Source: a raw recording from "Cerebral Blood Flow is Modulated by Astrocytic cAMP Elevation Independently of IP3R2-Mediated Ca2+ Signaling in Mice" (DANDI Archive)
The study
The authors ask whether a rise in astrocyte cAMP changes blood vessel diameter in mouse cortex, and whether this needs calcium release through IP3R2. bPAC, a bacterial enzyme that makes cAMP under blue light, was expressed in cortical astrocytes by AAV. Controls, IP3R2 knockouts, startle and whisker stimulation serve as comparisons.

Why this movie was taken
It is one of many recordings and was not chosen for what it shows. An awake female bPAC mouse, 11 weeks, received a 1 s blue-light pulse at 18.9-19.9 s; an even flash then is light leaking into the camera. Somatosensory cortex is seen from above with a one-photon macroscope. Left: fluorescence of Pink Flamindo, an astrocyte cAMP indicator that brightens as cAMP rises; vessels are dark. Right: smoothed brightness change from the first 18 s (mid-grey none, white brighter, black dimmer; ±28.8%). Blood volume, movement and bleaching also alter brightness; motion and bleaching are uncorrected. Single cells are not resolved. Four raw frames (5 Hz) are averaged per frame, 0.8 s apart, 0-119.2 s, an excerpt of a longer recording. Spatial scale is not recorded.

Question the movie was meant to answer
Does the indicator signal over the cortex change after the blue-light pulse, and if so in which direction, when and where?

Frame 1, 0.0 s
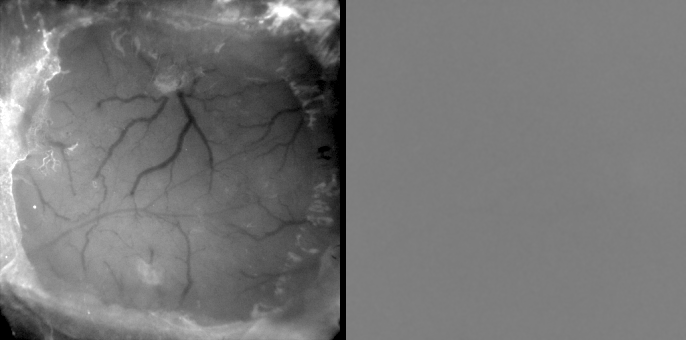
The astrocytes of this awake somatosensory cortex are at rest, 19 s before the blue pulse. They fill the tissue between vessels and wrap arterioles, capillaries and venules with endfeet, so they are placed to pass signals between neurons and blood supply. Normally noradrenaline and other transmitters acting on Gs-coupled receptors raise their cAMP through adenylyl cyclase, and phosphodiesterases break it down. Here bPAC bypasses the receptors: blue light should make it convert ATP to cAMP inside astrocytes, asking whether that alone can change vessel diameter.

Pink Flamindo gives the parenchyma a diffuse glow, the pooled signal of many unresolved astrocytes, with resting fluorescence that does not by itself give a cAMP concentration. Pial vessels stand out dark because blood carries no indicator and haemoglobin absorbs light. The thick, dark branching trunks are probably veins, and the long, paler vessel crossing the cortex may be an artery. The bright rim is probably window margin, bone or dural tissue rather than astrocyte signal.

The change map is nearly uniform mid-grey, including in the close-up, so the cortex sits at its baseline average, with no local cAMP event or marked blood-volume shift. Since the baseline includes this moment, that is partly expected.

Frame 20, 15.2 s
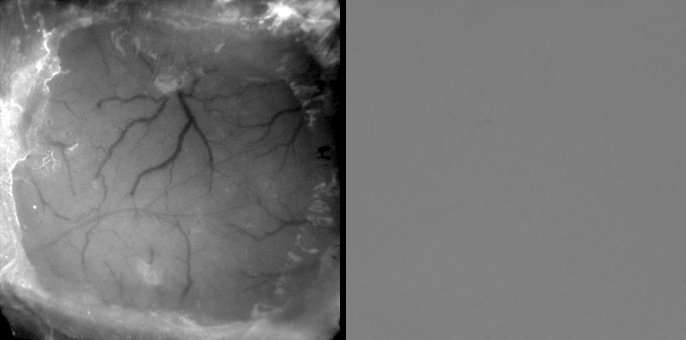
The astrocytes hold a steady resting signal up to about 4 s before the pulse: Pink Flamindo fluorescence stays within about 1% of baseline across the parenchyma in all but one frame, with no spreading wave or local patch of brightening. At rest, cAMP production and phosphodiesterase breakdown probably roughly balance, and the flat signal gives no hint of strong bPAC activity before blue light or of a large arousal-driven noradrenaline surge. Small or single-cell cAMP fluctuations would be averaged away here. There is also little sign of bleaching, though the baseline average includes this period.

The exception is at 9.6 s, when the whole field, window margin included, brightens by 1-2% for a single frame while the large, probably venous trunk and its branches turn brighter than the tissue. A cAMP rise should not reach the margin or vanish within a second, so slight brain movement, possibly with a brief fall in blood volume, is likelier. The trunk then dims faintly at 12.8 s and is almost back by 15.2 s, with a weaker trace along a neighbouring branch. These vessel changes probably reflect the awake mouse's movement or venous blood volume, not astrocyte cAMP. No lasting change in vessel calibre is visible.

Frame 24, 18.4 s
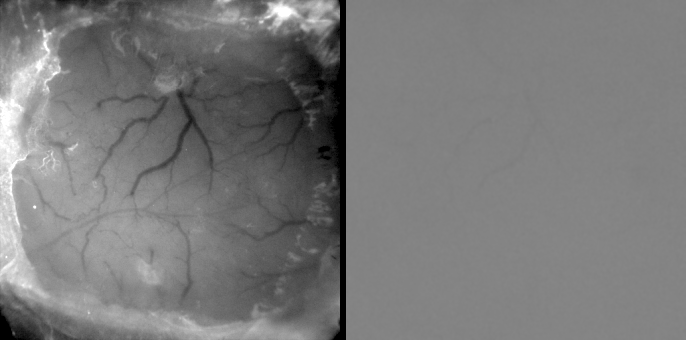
The astrocytes stay at rest right up to the pulse: Pink Flamindo fluorescence across the parenchyma remains within its small frame-to-frame flicker, with no patch or wave of brightening. This gives a flat reference in the last seconds before bPAC is driven, so a later sustained change would be hard to explain as a drift already under way. No flash is evident yet, so this frame shows no clear sign of blue light.

The vessels again show the only structure. The faint branch trace fades by 16.8 s, then slight dimming appears along the large, probably venous trunk at 17.6 s and involves several of its branches by 18.4 s. Like the 12.8 s episode, this probably reflects a small fluctuation in venous blood volume or slight brain movement in the awake mouse. It begins before the scheduled light, and vessel calibre does not visibly change, so it should not be read as a bPAC effect.

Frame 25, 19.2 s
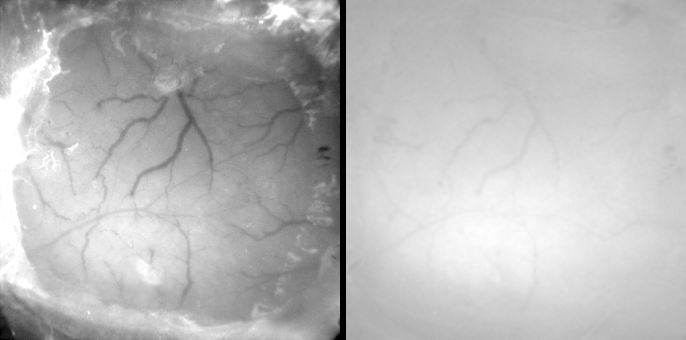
The astrocytes are now receiving blue light, so bPAC should be switching on: light absorbed by its flavin starts the enzyme converting ATP to cAMP. This brightening cannot by itself be taken as that cAMP. It appears across the whole field within one 0.8 s step, including the window margin, with no spread from a source, as expected for pulse light leaking into the camera; a comparison mouse given the same pulse also flashes across its whole field. A Pink Flamindo rise of unknown size could be mixed in with the leak.

The brightening is not perfectly even. It is strongest over the cortex around and below the long, pale vessel, at about 26% against 12-17% at the margin. More blue light may land or scatter back there, so astrocytes there may be driven harder, but an early indicator rise could also add to the pattern. Pial vessels brighten less than the tissue around them, probably because haemoglobin absorbs the light; that contrast need not mean more blood. No clear change in vessel calibre is visible. The cAMP response must be judged once the light is off.

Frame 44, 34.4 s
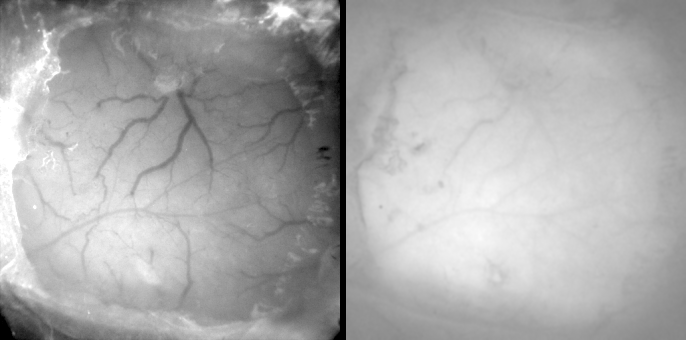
The astrocytes now show a sustained rise in Pink Flamindo signal, consistent with bPAC having made cAMP during the 1 s pulse. As soon as the light ends, at 20.0 s, the window margin falls by about a third, yet the cortex below the long, pale vessel is as bright as during the flash. The rise is broad, about 20% averaged over the cortex and at least 28% where strongest, without a travelling front, as expected if many astrocytes are driven together. It stays near this plateau until about 31 s, then eases by roughly a tenth by 34.4 s, probably as phosphodiesterases act and bPAC slowly shuts off. A brief extra brightening near 24.8 s is shared by the margin while the veins stand out less, so it probably comes partly from blood volume or movement and need not be the cAMP peak.

Blue light can photoactivate a related mApple-based sensor, but that effect fades within a second or so in other work (PMC3586699), and a comparison mouse is back at baseline by about 21 s, so light on the sensor alone explains this lasting rise poorly. More blood would normally dim the tissue. The pale vessel stands out more clearly by 34.4 s; a small dilation is possible, but no calibre change is clear.

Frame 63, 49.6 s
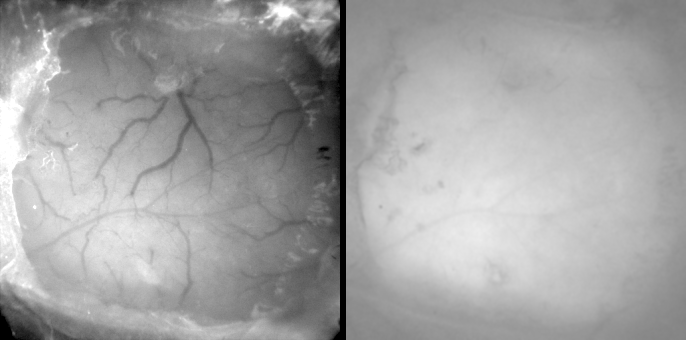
The astrocytes are slowly coming down from their cAMP rise, but 30 s after the pulse Pink Flamindo is still well above baseline across the cortex. The decline from 34.4 s is gradual, with small frame-to-frame wobbles, and keeps much the same pattern: strongest around and below the long, pale vessel, with no retreating front. Most regions still hold 70-80% of their plateau rise, so astrocytes so far seem to recover nearly in parallel, each region from its own level. In neurons, cAMP-gated currents evoked by a very short bPAC pulse halve in about 10 s (PMC8522238), so synthesis here is probably fading and phosphodiesterase breakdown increasingly dominates. Bleaching is probably a minor part, since a comparison mouse drifts by only about 1% over the same time.

The vessels behave differently. Venous branches brighten less than the tissue at most times, clearly near 44-44.8 s, but this contrast largely vanishes by 48-49.6 s, suggesting fluctuating blood volume or slight movement. The pale, possibly arterial vessel keeps its trace at full strength while the tissue around it fades by about a seventh. Indicator-free blood within brighter tissue would give a trace that fades with it, so some lasting dilation or added blood is possible. Its edges are too blurred by the tissue signal to show a clear calibre change.

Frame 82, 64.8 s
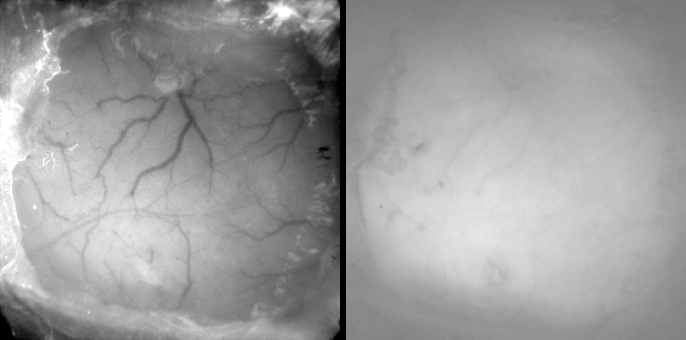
The astrocytes keep losing their cAMP signal, yet 45 s after the pulse Pink Flamindo remains clearly above baseline over most of the cortex. Recovery is no longer parallel. The cortex above the long, pale vessel has dropped to about half or less of its plateau rise, while the cortex below it still holds about 70%, so the difference is more than a weaker start. If bPAC has largely shut off by now, astrocytes below the vessel may simply have more cAMP left for their phosphodiesterases to clear, or clear it more slowly; a sensor close to saturation there would also stay bright longer.

The pale, possibly arterial vessel loses about half of its dark trace between 54 and 65 s, while the surrounding tissue fades only slightly. Indicator-free blood alone therefore explains that trace less well; a small dilation or blood-volume increase may be reversing, though no calibre change is clear. Venous branches dim repeatedly, most clearly at 51.2, 57.6 and 61.6-62.4 s, with weaker traces between, again suggesting fluctuating blood volume or slight movement rather than astrocyte cAMP.

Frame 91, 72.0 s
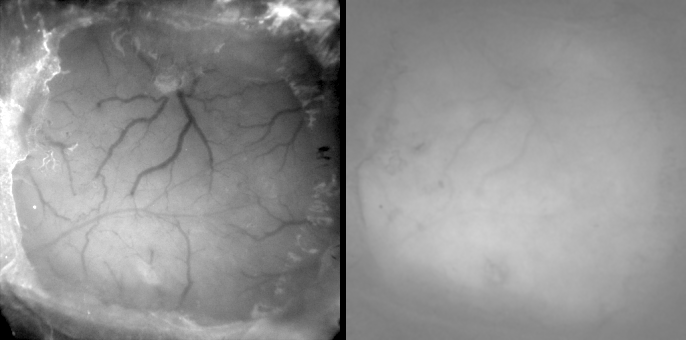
The astrocytes continue to lose their Pink Flamindo signal, but 52 s after the pulse most of the cortex is still above baseline. The regional split widens: astrocytes above the long, pale vessel keep only about 30-40% of their plateau rise, while those below it and along one side of the cortex keep about 60%. With no new light, this still fits phosphodiesterases clearing cAMP faster than any residual bPAC makes it, with each region finishing at its own time. The window margin also dims somewhat; part of that is probably cortical light scattered into it, but fieldwide bleaching or movement could contribute to the drop.

The veins fluctuate on a much faster scale. Their branches dim most at 65.6 and 67.2 s, stand out a little less at 68.8 s and then stay faintly darker than the tissue to 72.0 s, which suggests changing blood volume or slight movement rather than cAMP. The pale vessel's trace stays at about half its earlier strength, so its weakening has lasted. That would fit a reversing dilation or blood-volume increase, but no calibre change is clear.

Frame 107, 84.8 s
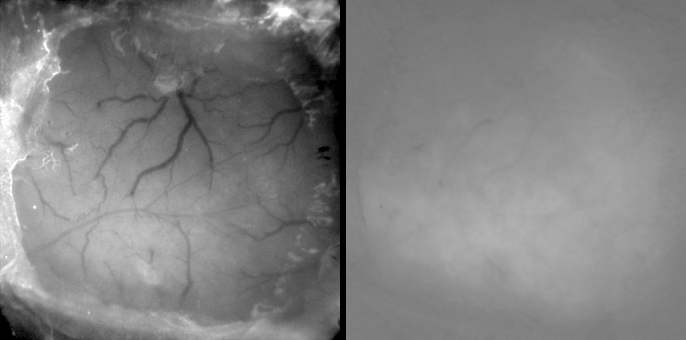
The astrocytes have lost much of their remaining Pink Flamindo signal: by 84.8 s, 65 s after the pulse, the cortex above the long, pale vessel is close to baseline, while the tissue around and below it and along one side still holds about 40% of its rise. The signal holds, or rises slightly, until 74.4 s and then falls faster than at any time since the pulse. The still-bright region shrinks as it fades: recovery begins above the pale vessel and at the window edges and reaches the tissue below last. This is slow and graded, so it need not be a travelling signal; astrocytes that started with more cAMP would come off a saturated sensor or saturated phosphodiesterases later and then drop quickly. The window margin darkens over the same seconds, partly from less scattered cortical light and perhaps from bleaching, movement or a blood-volume change, so the speed should not be taken as a cAMP clearance rate.

The veins keep fluctuating independently. The large trunk dims most sharply at 78.4 s and nearly matches the tissue by 82.4 s, while a short stretch of a neighbouring branch dims from 80.8 s onward. Such segment-by-segment changes suggest slight movement or local blood-volume shifts; no lasting calibre change is clear.

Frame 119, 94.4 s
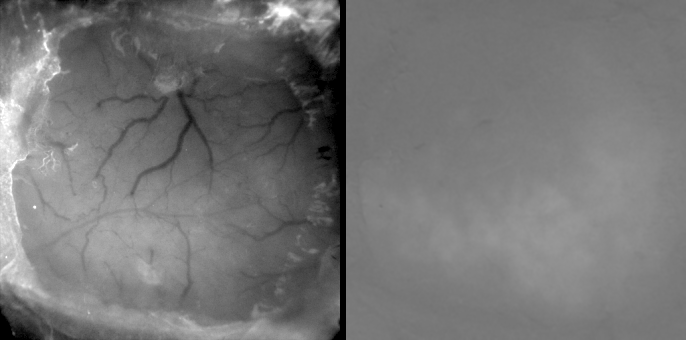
The astrocytes are close to rest over much of the cortex 75 s after the pulse, and the remaining Pink Flamindo rise is now weak and patchy, mainly below the long, pale vessel and along one side of the cortex. The signal dips, recovers to about its 84.8 s level by 88.8 s, then falls in all regions, most visibly between 88.8 and 90.4 s. The surviving patches stay in place as they dim, so they are tails of the original response rather than new cAMP events. They are not simply where that response was brightest: the strongest remnant now lies below the vessel but shifted toward that side, where the early rise was only intermediate. The brightness of the rise and the time to recover therefore seem to be set partly separately, for example by sensor level and background on one hand and bPAC load or phosphodiesterase activity on the other.

The cortex above that vessel now looks at or slightly below baseline, as does the window margin. A shared loss from bleaching, illumination or movement is therefore a likelier cause than cAMP falling below its resting level, and it also makes the true cAMP tail hard to time.

The venous trunk dims briefly at 89.6 s and a neighbouring branch at 90.4-91.2 s, both fading again by 94.4 s, with no clear calibre change.

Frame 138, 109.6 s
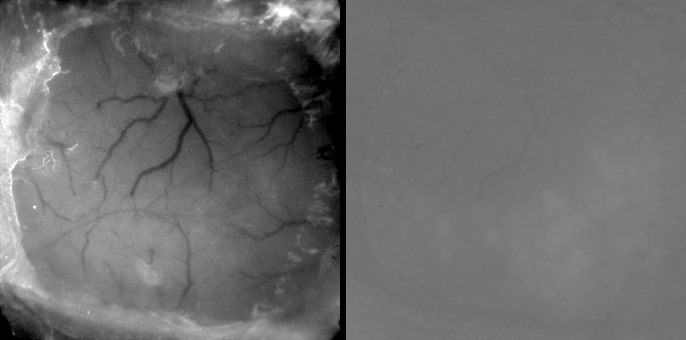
The astrocytes are nearly back to rest 90 s after the pulse. Pink Flamindo rises slightly at 95.2-96.0 s, then falls gradually, leaving by 109.6 s only faint patches below the long, pale vessel and along one side of the cortex. These patches fade in place, so they still look like the tail of the original response, with phosphodiesterases probably clearing the last cAMP. Much of the remaining cortex is about 2-3% below baseline, which again points to bleaching or another non-cAMP loss.

The venous tree now reverses its contrast: the trunk and several branches look brighter than the nearby tissue from 95.2 to 99.2 s, largely blend in over the next seconds, with the trunk briefly bright again at 105.6 s, then turn faintly dark at 108.8-109.6 s. This fits venous blood volume falling and then recovering, though a focus shift is possible. The small tissue rise coincides with the bright veins, and the late dimming with the dark ones, so haemoglobin absorption may shape both. No clear calibre change is visible.

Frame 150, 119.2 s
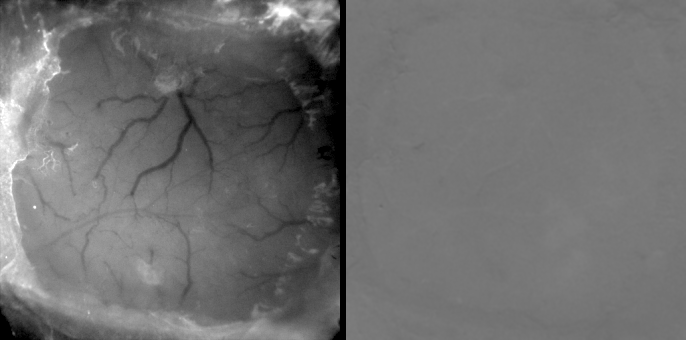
The astrocytes are almost back to their starting signal 99 s after the pulse. Pink Flamindo lifts slightly at 112.8 s, within its usual flicker, falls by 116 s and partly rebounds, leaving only a trace below the long, pale vessel at 119.2 s, seen as tissue slightly less dim than its surroundings. The last patches shrink in place, below the vessel and toward one side, not at the original brightest spot, which fits local differences in cAMP load or phosphodiesterase clearance. Because the whole field, margin included, now sits about 1-4% below baseline, bleaching or a similar loss may hide a little remaining cAMP.

The veins turn brighter than the tissue at 116.0-118.4 s, then mostly blend in. Here bright veins accompany dimmer tissue at first, so haemoglobin absorption alone does not link the two; movement or focus may contribute.

Overall, the indicator rose broadly after the pulse, held a plateau for about 10 s and faded over about 90 s, first above the pale vessel and last below it and toward one side, consistent with bPAC-made cAMP. A comparison mouse given the same pulse shows only the flash, which makes a light effect on the sensor an unlikely cause. No vessel calibre change was clear.

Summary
Astrocytes fill the cortex between vessels and contact them with endfeet. Receptor-driven adenylyl cyclases normally raise their cAMP and phosphodiesterases remove it. Here blue light should drive bPAC to make cAMP directly. From 0 to 18.4 s, Pink Flamindo stayed near baseline apart from a one-frame fieldwide flicker at 9.6 s. At 19.2 s the whole field brightened, margin included, from light leak with any early indicator rise mixed in. From 20.0 s the margin fell back, but the cortex stayed bright, at a plateau of about 20% (at least 28% below the long pale vessel) until about 31 s; a small bump near 24.8 s was shared by the margin. The rise was broad with no travelling front. It declined nearly in parallel to about 50 s, then unevenly: cortex above the pale vessel reached half its rise at about 60-67 s, cortex below and toward one side at about 78-82 s. It was patchy by 94.4 s and only a trace by 119.2 s, when the whole field lay slightly below baseline. This fits fading bPAC activity and phosphodiesterase clearance, with a small added loss from bleaching or movement. Vessel contrast fluctuated, including before the pulse, without a clear calibre change.

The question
Yes: the indicator signal rose after the blue pulse. Frames from 20.8 s onward show this most safely, because the increase outlasted the flash by over a minute and was concentrated in cortex rather than margin. It was broad but uneven, strongest below the pale vessel, and nearly gone by 119.2 s. The 19.2 s frame cannot separate leak from indicator, so the exact onset is hidden. Direction, approximate timing and place are therefore answered clearly for this animal. Rising astrocyte cAMP is the likely cause: a comparison mouse given the same pulse returned to baseline by about 21 s, and blue-light activation of a related sensor fades within about a second (PMC3586699). That is one comparison animal, so the group data still matter. The movie does not establish a vessel response.

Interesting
1. Where the signal rose most and where it lasted longest were not the same place. The last patches lay below the pale vessel but toward one side, where the early rise was only intermediate. A second awake recording of this mouse showed a similar regional order, so it is probably a lasting property of this cortex or its illumination. The pattern is fairly certain; its cause (light dose, bPAC or sensor expression, phosphodiesterase activity) is not. Map light and expression, vary the dose, then inhibit phosphodiesterases.

2. Several small spots and a branched structure near one side stayed darker in the change map than surrounding tissue from 20.0 s until the response faded, but stood out much less during the flash. Some match bright structures in the fluorescence view, so they are probably autofluorescent or indicator-poor, which argues against a uniform illumination rise. Confidence is moderate. Identify them by two-photon imaging.

3. The pale vessel's dark trace held steady from about 28 to 54 s while the tissue faded, then halved by 65 s and stayed weak. A small dilation or blood-volume increase that later reversed is possible, but brighter tissue beside indicator-free blood can also make a vessel look darker and wider. Confidence is low. Measure diameter with a plasma dye and two-photon line scans, with no-bPAC controls.

